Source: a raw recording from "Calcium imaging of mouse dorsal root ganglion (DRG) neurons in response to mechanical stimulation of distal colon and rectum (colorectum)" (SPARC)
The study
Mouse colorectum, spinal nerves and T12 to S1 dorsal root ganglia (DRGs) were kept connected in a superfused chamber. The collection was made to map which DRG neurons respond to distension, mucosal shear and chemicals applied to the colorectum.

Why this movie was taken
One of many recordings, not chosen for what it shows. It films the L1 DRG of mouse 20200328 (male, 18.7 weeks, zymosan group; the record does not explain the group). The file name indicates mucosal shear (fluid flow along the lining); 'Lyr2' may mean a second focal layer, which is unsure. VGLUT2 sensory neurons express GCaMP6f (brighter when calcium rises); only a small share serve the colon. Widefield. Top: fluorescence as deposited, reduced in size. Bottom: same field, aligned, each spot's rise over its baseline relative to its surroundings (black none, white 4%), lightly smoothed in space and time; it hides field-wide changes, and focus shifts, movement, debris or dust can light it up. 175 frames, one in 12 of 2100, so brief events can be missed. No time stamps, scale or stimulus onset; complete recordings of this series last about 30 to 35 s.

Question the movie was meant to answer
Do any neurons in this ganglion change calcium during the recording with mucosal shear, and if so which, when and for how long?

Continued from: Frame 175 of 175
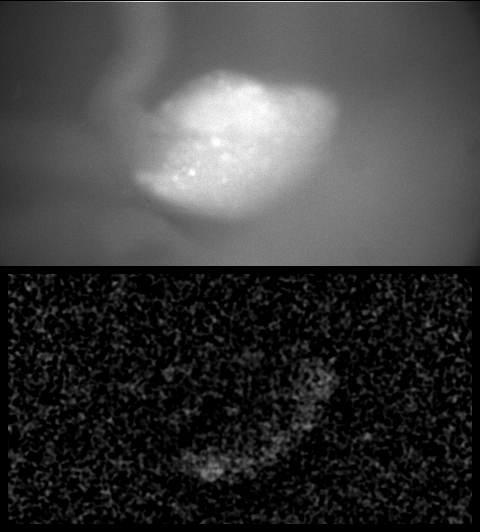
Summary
Sensory neurons in this ganglion link body tissues to the spinal cord. When an ending is stimulated, spikes can reach the soma and open calcium channels, and GCaMP6f reports the calcium. No time stamps came with the movie, so times assume the series' usual 30 to 35 s.

One soma already holds raised calcium at frame 1, about 2.7% above its later level relative to its surroundings. It keeps 60 to 70% of that after 5 s, holds near 45% until about frame 45, and sinks into the flicker around frame 53, about 10 s. From frames 28 to 29 the ganglion is displaced. Arcs near the groove and outside the ganglion change together and recur in other recordings of this ganglion, so they are probably fixed optical marks; the marginal band also follows the movement. As the displacement eases, a second soma-sized spot rises about one soma-width from the first, holds near 1.2% until about frame 117 and fades by about frame 145. A smooth crescent inside the margin returns after about frame 105 and persists; it resembles frame 1 and probably reflects position or focus. Most somata show no detectable calcium change.

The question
Partly answered. One neuron clearly changes calcium: its soma is above baseline from frame 1 and indistinct by about frame 53 (10 s). Frame 29 shows it surviving the displacement, but its onset was missed. A second neuron probably does: it rises between about frames 68 and 80 (13 to 15 s), stays up until about frame 117 (22 s) and is gone by about frame 145 (26 to 27 s). It keeps its place while the tissue creeps, and fades while the displacement is steady, so realignment explains it poorly. Its onset is less certain because the ganglion was still displaced, and a fainter return after about frame 160 is unsure. No other soma shows a convincing rise; small spots on the ganglion's edges remain unresolved. Because stimulus timing is unknown, the movie does not show whether shear drove either neuron. Movement, one focal plane and sparse sampling could hide small or brief responses.

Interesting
1. Both signals last far longer than the 1 to 2 s in which GCaMP6f usually recovers in DRG somata of a similar preparation (PMC6513768). This suggests firing that continues and then tapers, or unusually slow clearance; I am fairly sure of the slow time course, not its cause. Recording from earlier, with simultaneous soma electrophysiology, would separate these; blocking calcium stores or mitochondrial uptake would test clearance.

2. The second neuron lies next to the first and rises only after it has faded. Colonic inflammation increases coupling between neurons and between glial envelopes in sensory ganglia (PMC4602093), but direct electrical coupling should make the two rise together, so independent activation is likelier. My confidence is moderate that the second signal is calcium and low that the cells are linked. In the other shear recording of this ganglion, labelled layer 1, a spot near the first soma's place brightens for several seconds, so that cell may respond again. All original frames, stimulus timing and repeat trials with and without a gap-junction blocker would test this.

3. A few somata toward the tapered end stay bright without a clear rise. The brightness itself is clear; high GCaMP expression, high resting calcium or autofluorescence could explain it. Ratiometric calcium imaging, GCaMP immunostaining and imaging of GCaMP-negative tissue would distinguish these, and retrograde colonic tracing would show whether they serve the colorectum.

